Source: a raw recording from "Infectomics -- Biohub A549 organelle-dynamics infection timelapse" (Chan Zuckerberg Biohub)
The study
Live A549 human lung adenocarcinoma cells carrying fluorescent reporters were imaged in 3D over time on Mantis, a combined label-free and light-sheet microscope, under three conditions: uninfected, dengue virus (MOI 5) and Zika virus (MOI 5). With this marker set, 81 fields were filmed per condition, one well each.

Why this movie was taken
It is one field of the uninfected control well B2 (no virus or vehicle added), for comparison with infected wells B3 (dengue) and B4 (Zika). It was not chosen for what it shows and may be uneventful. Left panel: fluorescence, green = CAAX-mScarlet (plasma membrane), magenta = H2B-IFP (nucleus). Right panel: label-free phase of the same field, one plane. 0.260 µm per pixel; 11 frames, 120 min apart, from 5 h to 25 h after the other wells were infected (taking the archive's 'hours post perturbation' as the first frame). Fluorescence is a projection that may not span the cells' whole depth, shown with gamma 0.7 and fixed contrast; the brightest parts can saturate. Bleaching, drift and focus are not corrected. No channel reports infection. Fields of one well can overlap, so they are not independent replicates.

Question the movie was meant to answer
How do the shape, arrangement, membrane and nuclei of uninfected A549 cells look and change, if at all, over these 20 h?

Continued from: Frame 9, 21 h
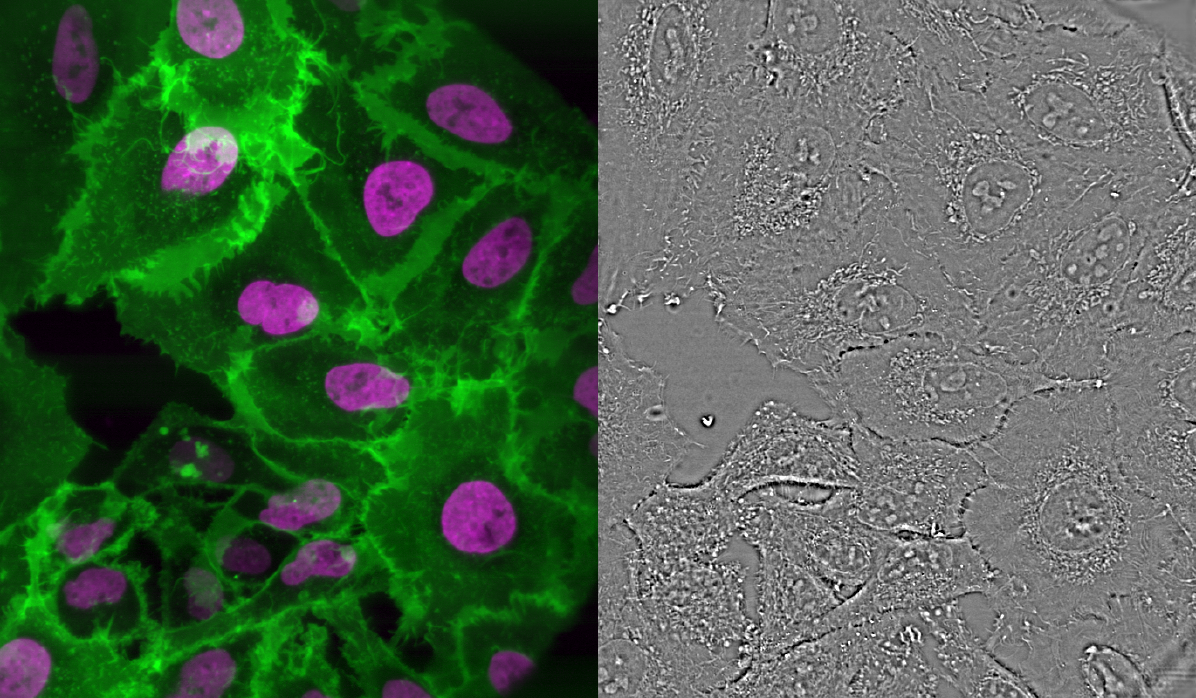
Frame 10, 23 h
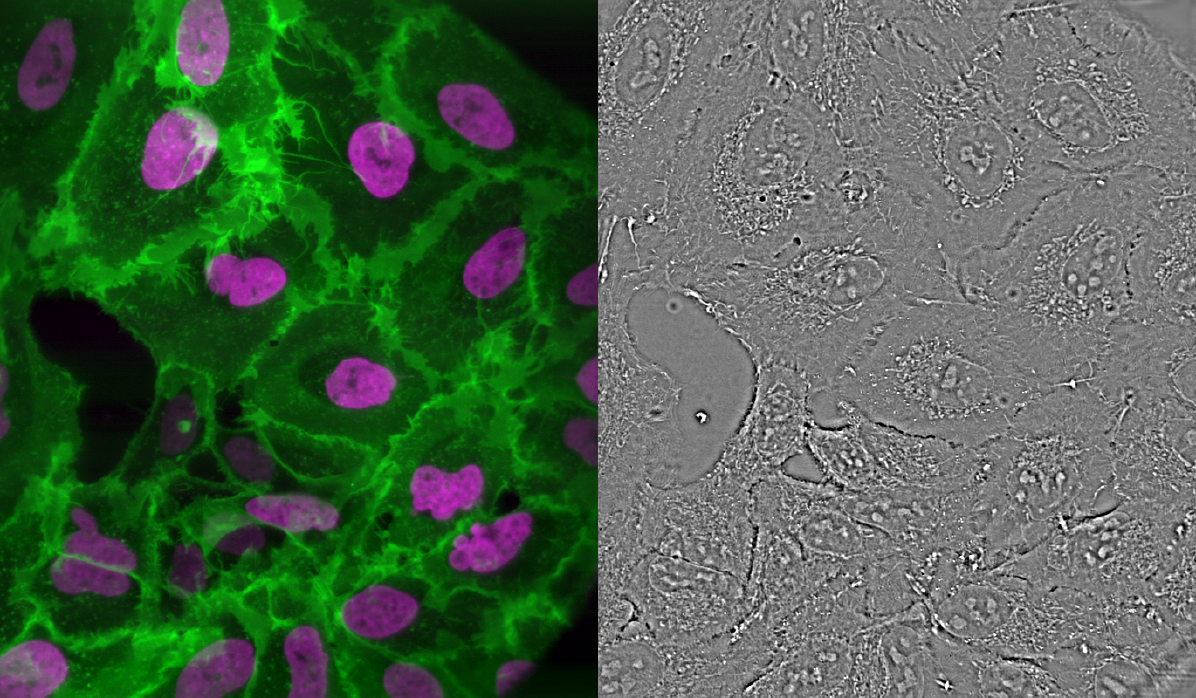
Division in these uninfected cells continues, with two more cells probably dividing since 21 h. The lower broad cell beside the lower-left group, whose nucleus was round and smooth at 21 h, now has two smaller, lobulated nuclei in its place. One carries small H2B-positive knobs, perhaps lagging chromosomes or uneven nuclear reassembly. The triangular cell also appears replaced by two dim, equally labelled nuclei in separate cells, and the prominent CAAX clump lies with only one. In both cases the daughters' summed H2B exceeds what was seen in the parent, probably because the parent nucleus was partly outside the imaged depth, so these two divisions are less firmly supported than the three at 21 h. A dim neighbour moving in is possible, but the nuclear count favours division.

The three earlier pairs are respreading, closing much of the space between them. One brighter pair, from the former spindle cell, has moved from about 15 to 34 µm apart, while another has nuclei pressed against a shared CAAX-rich line, which suggests two adjoining cells rather than one binucleate cell.

The gap has reshaped more than closed: the tall cell sealed its contact with the cell opposite, but the triangular cell's withdrawal opened space below. The new smooth, concave margin suggests tension.

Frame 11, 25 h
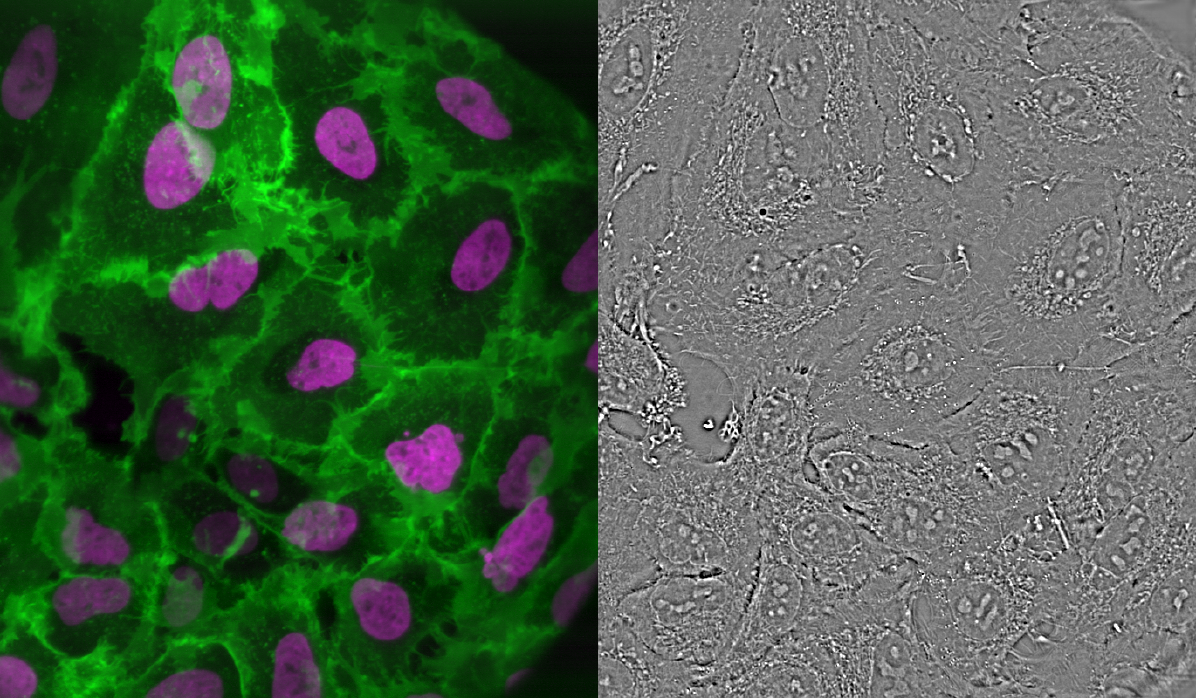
The uninfected cells have resumed closing the gap from several sides, shrinking it by more than half. Its smooth, taut margin is now ragged with CAAX-rich folds, and the cell entering at the field edge is strongly ruffled and rough in phase, so actin-driven protrusion probably overtook contractile tension. The two-lobed nucleus and the one below it moved about 8 to 11 µm gapward, with a deep cleft returning between the lobes.

The recent sisters are separating, supporting division. The lobulated pair went from about 18 to 32 µm apart; one nucleus keeps its knobs and the other has a small detached H2B body, possibly a micronucleus; such bodies arise from missegregated chromosomes (PMC8605325), though no segregation was seen here. The pair pressed together at 23 h now lies about 15 µm apart, confirming separate cells. Both dim sisters now show CAAX puncta.

No mitotic figure is evident. Uninfected variability therefore includes ruffling, division, irregular nuclei and transient gaps.

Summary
These uninfected A549 cells turned a sparse, gapped layer into a nearly continuous one by crawling, spreading and probably dividing. Actin-driven protrusion is known to push ruffles and lamellae forward, while adhesion and myosin contraction bring the body along. Here CAAX marked the ruffles, overlaps and threads, and H2B showed when nuclei followed.

From 5 to 11 h, cells stretched, let go and traded contacts, and two probable divisions appeared at 9 h, one with a likely midbody. From 13 to 19 h, ruffles came and went and neighbours closed the interior gap, sometimes in turn and sometimes together; the nucleus lagged, moved with the front or swung back. Three more probable divisions appeared at 21 h and two at 23 h, and the sisters respread within hours, often to 30 µm or more apart. Withdrawal of the triangular cell briefly reopened space, but by 25 h little gap remained. Visible nuclei roughly doubled, through both division and entry from outside the field.

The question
The movie answers it partly. Uninfected cells change considerably: separate or loosely linked cells at 5 h became a crowded, overlapping layer by 25 h. Membranes lost large isolated ruffles and gained contact folds, though ruffling continued. Most nuclei were smooth ovals, and smaller irregular nuclei appeared after probable divisions (9, 21 and 23 h). A shallow notch came and went at 9 to 11 h, but the deepest notches, at 17 and 19 h, had blurred edges and came with a loss of H2B signal that later returned at least in part, so they mainly show nuclei tilting or lifting out of the imaged depth.

Crowding, membrane puncta or an irregular nucleus alone therefore cannot indicate infection. Two-hour sampling missed mitosis itself and makes some identities uncertain. Daughters' summed H2B matched the parent in four of seven probable divisions; in the other three the parent was probably only partly captured. One field cannot set normal rates or show how infected cells differ.

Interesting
1. One nucleus stayed two-lobed from 5 to 25 h while its waist deepened and shallowed. Its H2B total held steady from 7 to 15 h, so it truly deformed then, but fell by about 40% by 19 h, when part was out of view. This suggests lasting envelope or chromatin organization, but two touching nuclei in one cell are possible. Persistence: fairly sure; cause: unknown. Full-depth 3D lamin and DNA imaging would separate these.

2. Five of seven probable divisions appeared between 19 and 23 h, in or beside the lower-left group. The parents' H2B levels differed several-fold, which argues against one recent ancestor for all; local mechanics or chance remain. Clustering: moderately sure; cause: low confidence. Minute-scale lineage tracking with a FUCCI cell-cycle reporter, across many wells, would test it.

3. The lower broad cell's presumed daughters had lobulated nuclei at 23 h; by 25 h one kept knobs and the other had a small H2B body nearby. Chromosome missegregation or uneven envelope reassembly could produce these; imaging stress might contribute. Small detached H2B bodies also lie beside nuclei in two other fields of this uninfected well, so they need no virus. Moderately sure of the shapes, unsure of the cause. Fast H2B imaging, centromere and lamin staining, and a low-light control would help.

